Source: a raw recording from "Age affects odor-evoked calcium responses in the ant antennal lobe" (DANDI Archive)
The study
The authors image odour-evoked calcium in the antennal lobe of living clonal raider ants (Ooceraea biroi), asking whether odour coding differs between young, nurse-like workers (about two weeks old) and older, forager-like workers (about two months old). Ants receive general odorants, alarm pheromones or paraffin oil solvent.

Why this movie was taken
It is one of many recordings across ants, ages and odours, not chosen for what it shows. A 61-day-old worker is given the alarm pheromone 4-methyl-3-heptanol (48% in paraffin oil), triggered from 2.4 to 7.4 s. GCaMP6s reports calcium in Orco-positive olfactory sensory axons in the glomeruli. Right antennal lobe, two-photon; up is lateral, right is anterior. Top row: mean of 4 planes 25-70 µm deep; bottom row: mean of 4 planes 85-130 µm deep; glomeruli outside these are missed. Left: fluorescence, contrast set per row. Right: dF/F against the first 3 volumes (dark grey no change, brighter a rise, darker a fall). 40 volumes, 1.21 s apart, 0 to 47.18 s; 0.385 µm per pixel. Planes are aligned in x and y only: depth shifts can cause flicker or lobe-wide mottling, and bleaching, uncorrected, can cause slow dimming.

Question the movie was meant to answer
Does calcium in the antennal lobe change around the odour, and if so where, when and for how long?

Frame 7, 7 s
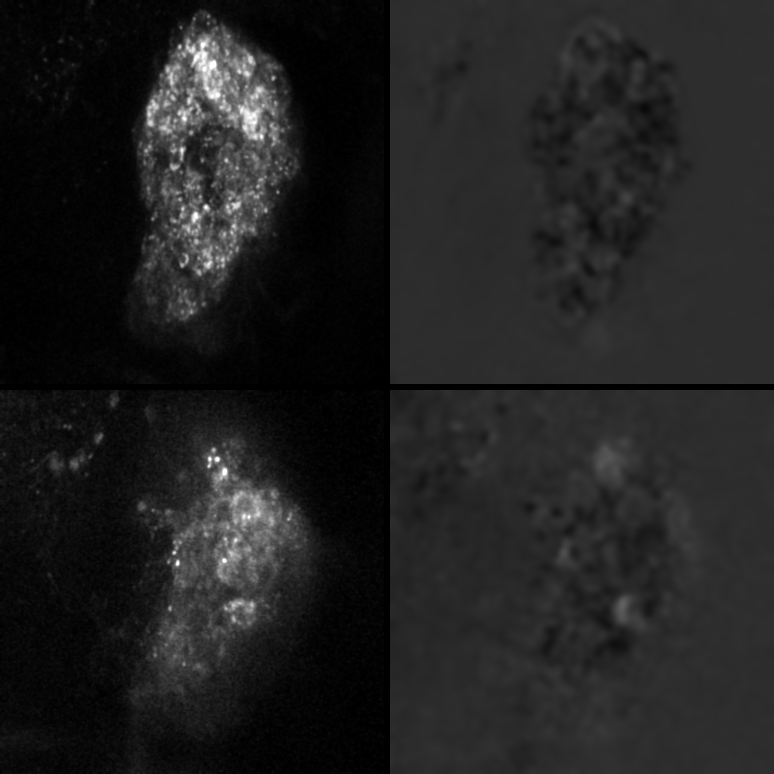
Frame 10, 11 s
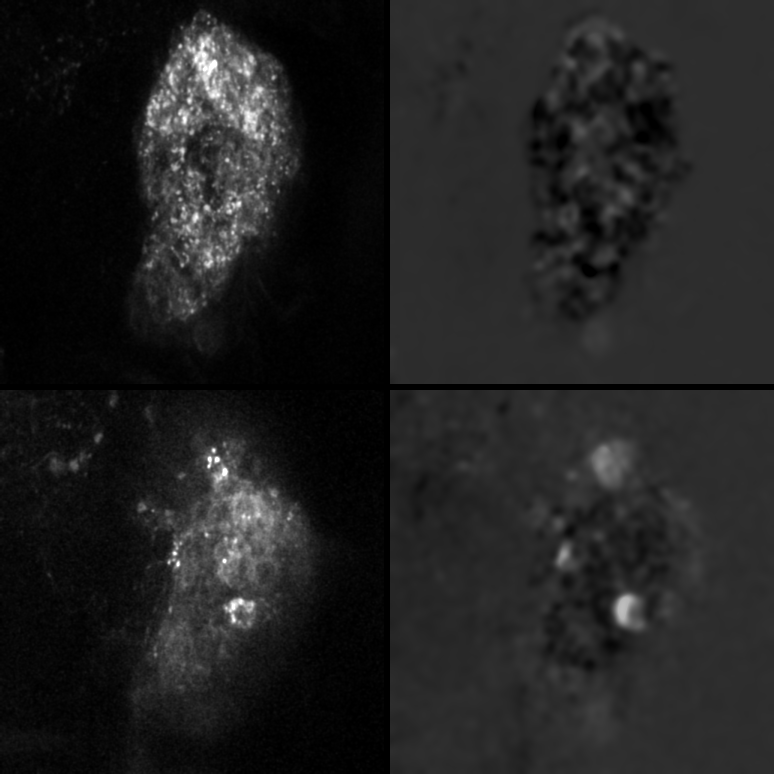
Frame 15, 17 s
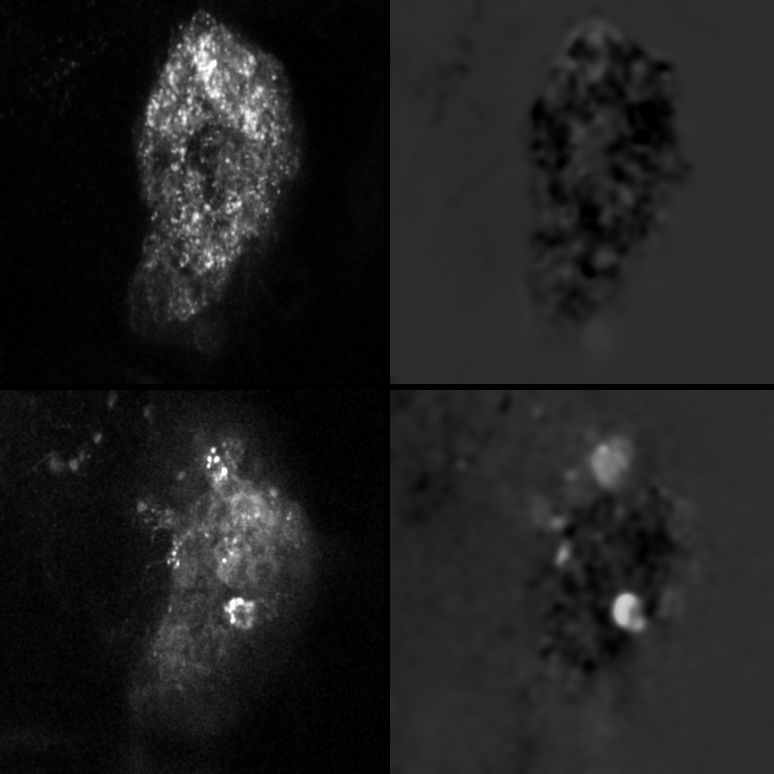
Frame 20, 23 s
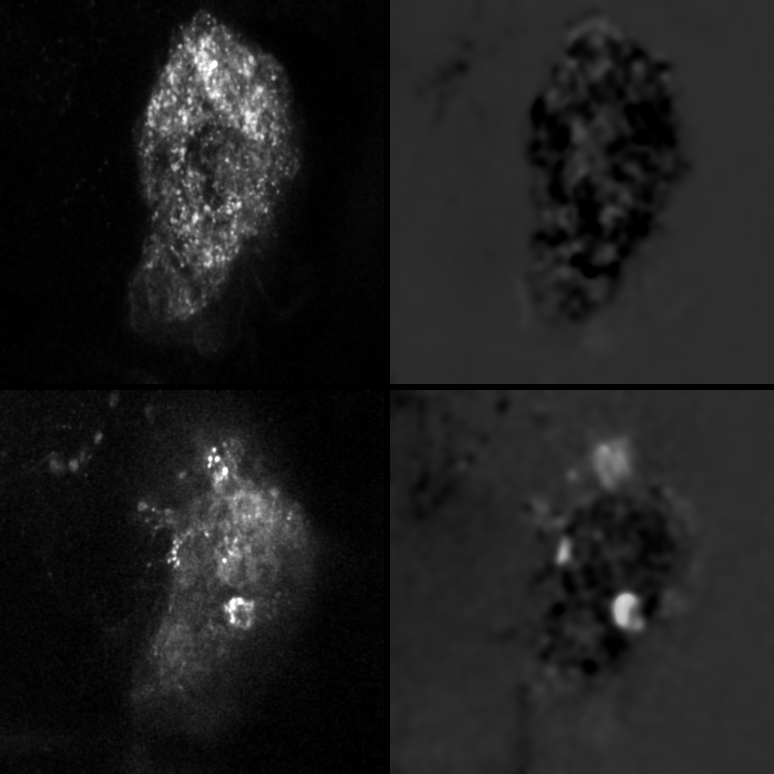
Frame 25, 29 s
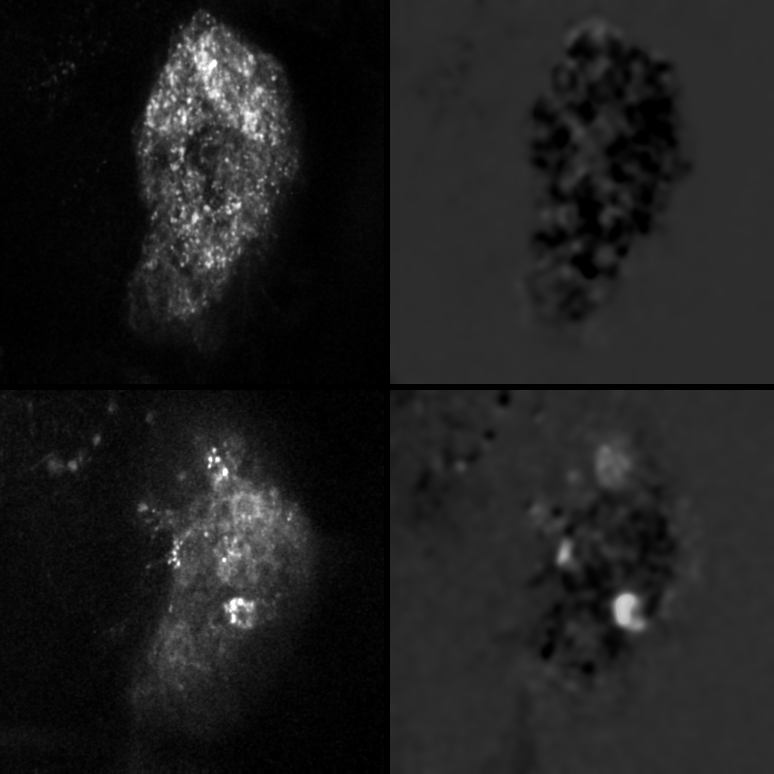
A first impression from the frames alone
One medial glomerulus keeps gaining signal for about 10 s after a 5 s pheromone pulse, holds a plateau, then falls in place. Seen: the ring brightens locally from about 6 s, climbs to about 90% above baseline by 17 s, stays near that level to about 29 s and falls to about a third by 47 s. The rest of the deep lobe and the superficial mottling stay displaced, so tissue returning to its old depth does not explain the fall. Known: GCaMP6s decays within seconds or less, so the indicator alone cannot hold or raise the signal this long. Inference: the axons probably keep firing, because pheromone lingers in the air or sensillar lymph, because the receptor switches off slowly, or because terminal calcium is prolonged by presynaptic facilitation. For an alarm signal, such persistence could prolong arousal after the source has gone. Similar slow courses with other odours in this preparation favour lingering odour.

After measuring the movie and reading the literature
Ant smell-centre response far outlasts the scent pulse
In one ant, in both trials examined, a spot in the smell centre kept brightening for roughly ten seconds after a five-second puff of alarm scent ended, stayed bright until about 25 to 30 seconds and then faded; why is untested, and slow responses to other odours in the same set-up make lingering scent the likeliest cause.

Tests that could settle the cause cannot be run: there is no solvent movie, dose series, odour measurement at the antenna or spike recording. What follows separates what is seen from what is inferred.

Seen: in one 61-day-old ant, sensory axons of a ring-shaped glomerulus respond to 4-methyl-3-heptanol much more slowly than the pulse that triggers them. When the trigger ended at 7.4 s the ring had gained about 8%. It was half-way up at 10.9 s, above 90% of its peak from 15.7 to 29 s, and half-way down at 37.5 s, or 41 s relative to the lobe. The whole ring gained about 60%; the first reader's 90% fits the brighter half. None of 325 equal circles elsewhere rises or falls as much. A second trial in the same ant also rises and falls beyond all 337 controls, so the event occurs in 2 of 2 trials of this glomerulus. The repeat is weaker, and its timing matches only after division by the lobe signal.

Could processing make this? The panel averages four planes 15 um apart, aligned only sideways, and single planes are not available. Slow drift does overlap the rise and blurs the exact times. It is unlikely to create the event: the maps of early rise, plateau and later loss agree (r 0.93 and 0.88), whereas those of a neighbouring glomerulus do not.

The wider claim is weak. In two other ants given the pheromone, bright sites rise, but 0 of 2 ants show a fall clearly separable from drift, and glomeruli were not matched. Slowness is not peculiar to the pheromone: an ethylpyrazine glomerulus in the same ant rises with nearly the same timing, and four of five 3-hexanone sites in another ant peak sooner but mostly decay slowly.

Inferred: the simplest account is odour that arrives late and clears slowly at a 48% dose. In moths, a 15 cm tube blunts a low-volatility odour, and earlier sustained pheromone responses were attributed to tubing (PMC11449909). Clearance is not sufficient, because sites in one 3-hexanone movie start and decay differently. Receptor shut-off, sustained firing (known in flies, PMC4994068) or presynaptic calcium may add to it. A benefit for alarm behaviour is untested.

The source's captions indicate that it plots such time courses, and its analysis covers frames 6-40; the text I read comments on kinetics only for 3-hexanone in one glomerulus. This is a sound observation in one ant, a new example of a known kind.

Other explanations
1. Slow receptor shut-off or sustained firing after the odour has gone (about 27%). For: decay differs between glomeruli in one movie; firing for seconds after intense pulses is known in flies (PMC4994068); some long activity remained in moths after tubing effects were reduced. Against: another odour and glomerulus in the same ant are also slow; no electrical record.
2. Prolonged presynaptic calcium without continued firing (about 10%). For: prolonged receptor-axon calcium occurs in flies (PMC5960692). Against: it explains persistence less well than a rise continuing after valve closure.
3. Motion, bleaching, projection or display as the whole cause (about 4%). For: slow pattern drift overlaps the rise, and the panel averages only 4 planes 15 um apart. Against: 0 of 325 and 0 of 337 control circles match, and the rise, plateau and loss maps agree. As distortion of the timing it is certain.
4. Response to air switching or solvent (about 4%). The source confirmed constant baseline signal to oil in each ant; not testable here.
Indicator saturation may flatten the plateau in addition; untested.

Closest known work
Nearest: PMC11449909 (opened), moth and fly receptor neurons: attributes earlier sustained pheromone responses to odour interacting with tubing, yet finds residual long activity that may be physiological. Differs: electrical recording, other species. 
PMC11265976 (opened): same data; captions indicate that it plots time courses, but it does not discuss this persistence. 
PMC4994068 (opened): fly sensory neurons fire for seconds after intense pulses, with terminals sharpened by GABA; shorter scale. 
PMC5960692 (opened): fly receptor-axon calcium classed as on, off or prolonged after a near-rectangular, PID-checked pulse; most positive responses fell rapidly. 
PMC9941220 (opened): attraction of this ant to 4-methyl-3-heptanol persisted beyond the first minute; behaviour, not calcium. 
PMC10334690 (Hart 2023, parent imaging paper): tried, not in the open collection; it may show the same kinetics. 
Left as new: only the described timing of one glomerulus in this ant.

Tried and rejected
Rejected as the whole cause: noise, bleaching, clipping, depth shift. Withdrawn from my first draft: that settling was over before the rise (slow pattern drift overlaps it), and that the repeat has the same raw time course (only the lobe-normalised one matches).
Results against a general claim: 10 of 12 sites measured rise beyond all controls, but sites were picked because they brightened, so this is not an unbiased rate. Only 6 of 12 fall beyond all controls on both measures (the ring in 2 trials and 3-hexanone sites a, b, c, e). 3-hexanone site d is not clearly above controls (4-6% match it). The same ring with ethylpyrazine rises (0 of 240 controls) but its fall is not separable from drift (1.2% raw, 14% normalised); whether this is a weak response, carry-over or drift is unknown, and it argues against odour-specificity.
The two other brightening sites in the main movie step up at frame 3 with the settling movement and were not used. Dips at frames 31-32 in rec_16045879 are treated as motion. Literature searches found no report of this glomerulus's persistence.

